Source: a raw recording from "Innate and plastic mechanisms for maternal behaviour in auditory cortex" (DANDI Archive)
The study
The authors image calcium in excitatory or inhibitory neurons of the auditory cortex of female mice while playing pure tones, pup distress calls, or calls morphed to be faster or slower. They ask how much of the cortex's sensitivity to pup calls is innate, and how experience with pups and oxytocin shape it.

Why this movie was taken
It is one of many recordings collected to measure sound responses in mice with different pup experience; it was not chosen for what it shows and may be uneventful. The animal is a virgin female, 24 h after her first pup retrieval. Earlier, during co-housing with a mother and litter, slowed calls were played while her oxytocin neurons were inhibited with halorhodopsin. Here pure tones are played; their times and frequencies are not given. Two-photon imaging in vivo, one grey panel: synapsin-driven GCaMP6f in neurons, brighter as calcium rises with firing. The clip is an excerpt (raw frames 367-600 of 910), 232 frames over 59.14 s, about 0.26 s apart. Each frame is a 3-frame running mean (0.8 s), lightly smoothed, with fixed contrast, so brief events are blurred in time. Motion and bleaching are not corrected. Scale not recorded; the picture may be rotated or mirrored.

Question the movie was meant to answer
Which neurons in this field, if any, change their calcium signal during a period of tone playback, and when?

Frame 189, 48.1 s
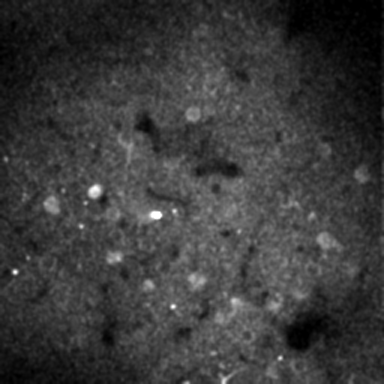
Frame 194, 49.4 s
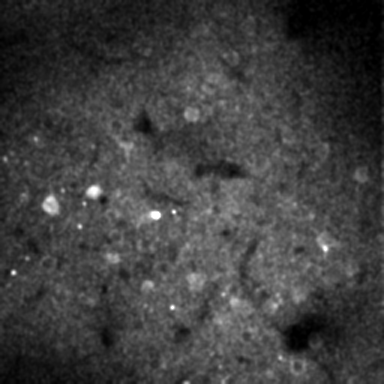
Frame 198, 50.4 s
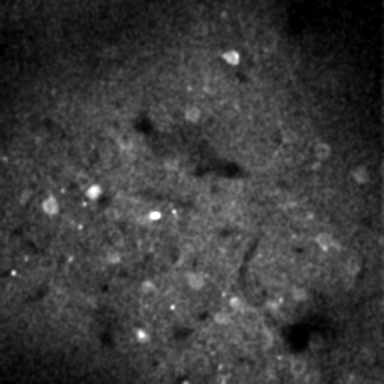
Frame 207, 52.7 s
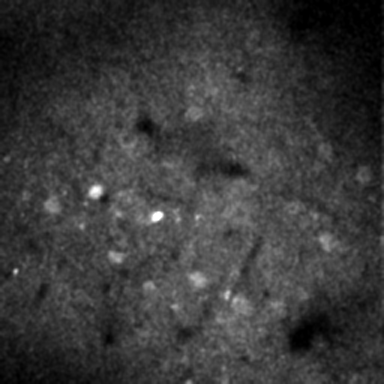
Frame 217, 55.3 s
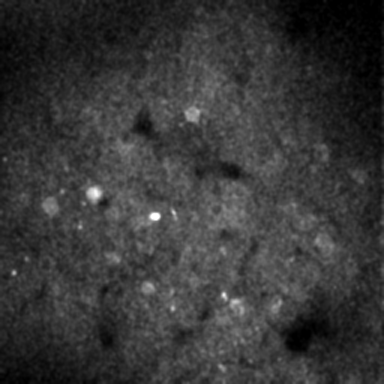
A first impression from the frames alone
Field-wide neuropil brightening precedes paired bursts in two distant cells. Seen (notes): diffuse glow rises from about 49.4 s to about 14% above usual at 49.7 s. Two widely separated somata, nearly invisible before, then peak together at 50.2 s and quieten. The vessel interior and the brightest soma hold steady, which argues against an illumination change. Inference: a volley into many axons and dendrites may have driven only a few cells past threshold. Sound, an arousal change, movement or a spontaneous population event could each do this.

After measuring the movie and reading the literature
Whole-field glow peaks as several neurons fire
Once in this minute-long clip, the haze of fine nerve fibres across a patch of mouse hearing cortex brightened by about 14% over two seconds, and two far-apart, previously quiet cells lit up as the haze peaked while at least three others had begun slightly earlier; what caused it could not be tested.

Neuropil is the mesh of axons and dendrites between cell bodies; its calcium signal averages many processes. The first reader saw it brighten, then two distant cells fire. What could not be tested comes first: sound times, pupil, locomotion and a calcium-independent channel are absent, so the cause is open, and this is one event in one clip.

The brightening is real. With somata masked and frames aligned, neuropil reaches +13.6% at frame 195 and is near baseline by 198; no other peak exceeds 7%, and 59 of 59 measurable tiles rise. The two cells are real and have their only clear event here.

Three details change. First, at least three other cells are active by frames 193-195, two of which also fire at other times. Second, frames are 0.8 s running means, which blur order. Undoing this, the ramp starts earlier, but the neuropil peak and the main step of both cells fall in the same 0.26 s frame, whatever smoothing is used. Third, vessel interiors rise, by 0.66 of the fraction in surrounding tissue (95% CI 0.49-0.83), and the brightest object seems constant because 29% of its pixels are saturated.

Could processing or an artefact make it? Averaging blurs timing but cannot create a rise in every tile, and the excerpt hides how often it recurs. A gain change should lift vessels and tissue equally, which the interval excludes. Light spread into lumens is ordinary (about 0.6 published), but here lumens barely follow quiet neuropil, so a small stray component is possible. Movement explains much ordinary neuropil fluctuation (r=0.67 with a focus-like pattern) and the template match dips during the event. Yet the event survives regression, and the only spots that dim are filter surrounds of the two bright cells, unlike a focus shift.

Best explanation: a brief population event with sparse strong somatic firing, about 70%, inferred. Weak neuropil-cell coupling appears in 4 of 5 other movies, but only 3 of 5 pass the dimming control and the result shifts with threshold. None clearly repeats the event. Within this movie 4 of 7 neuropil maxima come with bursts and 3 do not. That a volley drove the cells is untested, and cells active before the peak argue against a simple order.

The record does not mention it; the paper could not be opened. Coherent neuropil fluctuation is established in visual cortex (PMC5519560). This is a single example of known biology, so I score it low.

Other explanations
1. Illumination or detector gain change, about 4% as sole cause. For: dF nearly proportional to baseline over 130-1300 units; lumens rise. Against: lumen/tissue ratio 0.66, CI excludes 1; cells flash by 200-300%.
2. Axial movement or brain pulsation, about 10% as main cause. For: quiet neuropil correlates with the first pattern component (r=0.67) and inversely with speed (r=-0.42), so much ordinary fluctuation is movement; template correlation dips. Against: event survives regression, no independent dimming, calcium-like decays. A focus direction never sampled elsewhere cannot be excluded.
3. Light from the two somata, under 2%: masked, and far tiles rise too.
4. Stray or out-of-focus fluorescence adding a small common offset, about 40% as a minor contributor: would explain the lumen rise; ordinary spread of neuropil light (published ratio about 0.6) is the alternative.
5. Coincidence of A and B with an unrelated surge, about 10%: each has one event in 59 s and both step in one frame, but the pair was chosen afterwards and this is n=1.
6. Tone, arousal, movement-related or spontaneous cause: not separable.

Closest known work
Nearest opened: PMC5519560 (passages read; mouse V1, OGB and GCaMP6s). Same: neuropil fluctuates coherently over at least 200 um independently of the stimulus and is more reliable than somata; lumen-to-neuropil signal is typically 0.6 through contamination. Differs: visual cortex, gratings, many trials and brain states. What is left as new: only this one example in auditory cortex and its single-frame timing, not a principle.
PMC5955878 (passages read; stargazer V1): neuropil and most somata are lower during absence seizures. Differs: seizure model, suppression.
Openings only: PMC5823956 (neuropil contamination); PMC8664861 (subthreshold input imaged with spikes); PMC8853659 and PMC5105162 (arousal and cortical or neuromodulatory activity).
No auditory-cortex paper showing this event was found; the search covers titles and abstracts only.

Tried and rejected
Lumens hold steady: rejected. Brightest object as illumination control: rejected, saturated. Strict neuropil-then-two-cells order: rejected after undoing the running mean; a synthetic step was recovered at the right frame and the result holds for four smoothing strengths. Spreading wave: tile peaks differ by 1-2 frames with no usable front. My first position for cell B was wrong, replaced from the residual map. Dimming blobs at 196-198 first looked like focus change but all surround A or B. Motion-corrupted stretches (frames 93-101 of 15981226, near 37 of 15981211) were not used as replicates. Deconvolved lumen traces are too noisy to time. Recurrence of A and B in the same mouse: fields do not match.

